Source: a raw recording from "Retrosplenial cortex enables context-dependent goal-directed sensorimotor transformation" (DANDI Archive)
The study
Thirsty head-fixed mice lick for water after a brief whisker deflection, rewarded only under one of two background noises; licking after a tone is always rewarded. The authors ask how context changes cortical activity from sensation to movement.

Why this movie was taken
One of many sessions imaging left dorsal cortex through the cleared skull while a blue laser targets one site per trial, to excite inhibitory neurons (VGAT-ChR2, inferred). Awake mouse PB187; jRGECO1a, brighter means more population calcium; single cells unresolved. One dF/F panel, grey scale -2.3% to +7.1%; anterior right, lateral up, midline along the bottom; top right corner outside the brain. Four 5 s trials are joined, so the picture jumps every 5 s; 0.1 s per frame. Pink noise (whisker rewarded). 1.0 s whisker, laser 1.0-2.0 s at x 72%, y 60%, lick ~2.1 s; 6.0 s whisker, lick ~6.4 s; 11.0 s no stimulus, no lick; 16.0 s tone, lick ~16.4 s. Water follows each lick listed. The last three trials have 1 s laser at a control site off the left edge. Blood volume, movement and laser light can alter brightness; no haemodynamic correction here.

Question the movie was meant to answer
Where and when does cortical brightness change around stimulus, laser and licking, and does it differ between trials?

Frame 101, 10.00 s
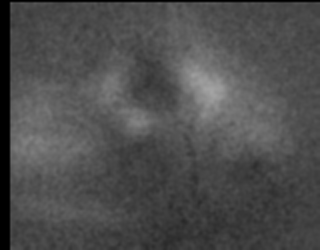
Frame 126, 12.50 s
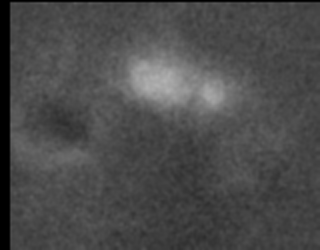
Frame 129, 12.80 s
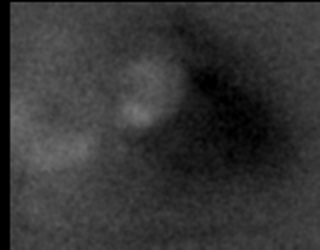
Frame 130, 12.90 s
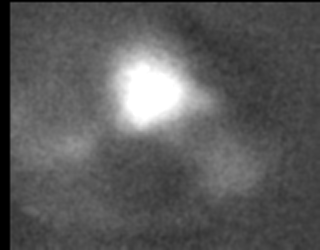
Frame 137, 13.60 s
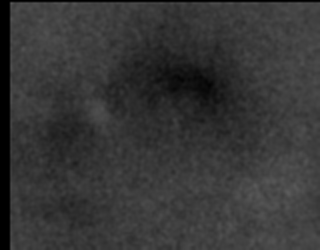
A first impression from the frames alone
Control laser aimed outside the brain coincides with strong posterior suppression. Frames: posterior cortex goes from about 2% above to about 2% below baseline as the laser starts in trial 3. It reaches the scale floor by 12.0 s and recovers over about half a second after laser offset. Trial 4 dips over the same window, interrupted by the rise around the lick; trial 2 shows only a weak, edge-limited dip. Earlier notes report the same drop in another session of this mouse. Established: blue light raises jRGECO1a fluorescence, so a direct optical artefact should brighten the tissue. Inference: scattered light recruits ChR2-expressing inhibitory neurons there, so the control is not neutral. The weaker effect in cue trials suggests that strong drive can override it. Spontaneous posterior dips (4.7, 15.3, 18.7 s) and a visual response to the flash remain alternatives.

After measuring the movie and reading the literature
Off-brain control laser can quieten posterior cortex
With the blue laser parked just outside the brain as a control, the back of the mouse cortex dimmed in all five trials without licking (two mice) and brightened again as the light went off, so this control was probably not neutral there; why it happens was not tested.

A blue laser parked just off the posterior edge of the brain serves as the control for local silencing. The tests that would settle the cause (ChR2-negative jRGECO1a mice with this site, masking light, power series) could not be run, so what follows establishes timing and place, not mechanism.

In the main movie's no-stimulus trial, posterior cortex dims as the laser starts, stays dim for its second and recovers when it stops; the mean fall is 2.3 percentage points while anterior cortex barely moves. The movie's other two control trials, both with a cue and lick, do not stand out: one net fall of 0.47, one net rise of 1.05, neither with a significant recovery at offset.

Across four laser movies, all 5 control trials without a lick fall (PB187 four, PB189 one), 4 of 5 beyond z -2. None of 5 lick trials does. Brightness steps up at laser offset beyond the laser-free 99th percentile in 8 of 10 control trials, in three mice, with a posterior mean map. Spontaneous dips of the shallower size occur in 6% of windows without laser, and individual minima lie outside posterior cortex in 2 of 5 no-lick trials, so the evidence rests on timing and repetition. The statistics are nominal.

The best explanation, unproven, is that light reaches posterior tissue and excites ChR2-bearing inhibitory neurons. Location matters: neither of two anterior-laser trials shows a posterior dip or offset step, though just one is free of stimulus and lick; both no-stimulus trials with posterior on-brain sites reproduce the dip; two cue trials with lateral posterior sites were mixed. Light on jRGECO1a brightens it, and the one quiet tdTomato control trial had no step. Such inhibition is known to spread a millimetre or more and rebound (PMC6892606), but clear rebound above baseline appears in only 2 of 5 trials here.

The main rival is that the mouse sees the light. The dip overlies visual cortex, by inferred position, and opsin-free light can drive visual cortex, though with increased firing. A fast ripple is suggestive but undersampled.

The source paper uses off-brain light as its reference. Passages read do not report posterior suppression; Fig. 4C's control series might show it. Mean change near retrosplenial cortex is small, so the paper's main conclusion is not challenged. What remains new is narrow: a known kind of off-target effect, seen with this control position in these sessions. Averaging all control trials against no-laser trials, with ChR2-negative mice, would decide it.

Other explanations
1) Mouse sees the flash; visual cortex is suppressed or oscillates: about 18%. For: dip overlies visual cortex, ripple, opsin-free light drives visual cortex (PMC11543908), no masking light found in passages read. Against: that paper reports increased firing; no rise precedes the dip; no posterior dip in one clean anterior trial (off-brain surfaces may reflect more light to the eye). Untested.
2) Spontaneous dips or regression to the mean: about 6%. For: dips occur off-laser; strong regression (slope -0.40); the PB189 no-lick trial was already falling before laser. Against: matched null; offset step in 8 of 10.
3) Optical or jRGECO1a artefact: about 3%. Against: beam spots brighten; gradual recovery; the paper's opsin-negative mice show local photo-activation without widespread inhibition, by caption.
4) Blood volume or movement: about 3%. Against: speed, and no step in the one quiet tdTomato control trial. That trial has a slow uniform decline (-0.6 to -0.9), and tdTomato lick trials change greatly, though with another shape.

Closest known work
Nearest: PMC6892606 (opened, passages). VGAT-ChR2 photoinhibition spreads beyond the light; a light tail activates interneurons >1 mm away at 14 mW; rebound at offset. Same: sign, spread, rebound. Differs: beam on brain, electrodes. Left as new: only that an off-brain control position in this dataset coincides with posterior dimming.
PMC11543908 (opened, passages): light without opsins raises visual cortex firing; abolished for 473 and 594 nm by dim ambient light. Differs: implanted fibre, opposite sign.
PMC4686123 (opened, passages): optogenetic light activates retina and alters behaviour.
PMC9376099 (opened, passages): flashes evoke slow cortical waves; relevant to the ripple.
PMC8324299 (opened, passages): cortical inactivation in a visual task; nothing on this found.
PMC8018737 (abstract only): 5 Hz V1 oscillations evoked by familiar stimuli. PMC8457825 (abstract only): side effects of cortical inactivation.
PMC13313688 (opened, passages): source; uses the control, effect not reported in what I read.

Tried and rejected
Net change alone: it does not separate lick trials from background (0 of 5 beyond z -2), so offset steps were added; that measure was chosen after seeing the traces. Raw null: regression to the mean is real and was removed. First-bin drop as a specific sign: rejected, also seen in the anterior-laser trial. Universal rebound: rejected, clear in 2 of 5. tdTomato lick trials as controls: dominated by large movement or stray-light change. Ripple as proof of a visual response: post hoc, p = 0.03, undersampled, also with posterior on-brain sites.
Processing checks: subtracting a per-pixel percentile is a constant and cannot make a change in time; the 5-frame average and 0.8 px smoothing cannot make a posterior dip at laser times; trial joins are 1 s before laser onset; display clipping shrinks the dip. Imaging frames were interleaved with laser pulses, and leaked light would brighten. Averaging may exaggerate spatial consistency (single minima scatter), may distort the ripple, and the excerpt of four trials per session limits any estimate of frequency or size. Retrosplenial region: mean dip near the midline at x 30-50% is only -0.3 to -0.7, so no claim about the paper's RSC result.

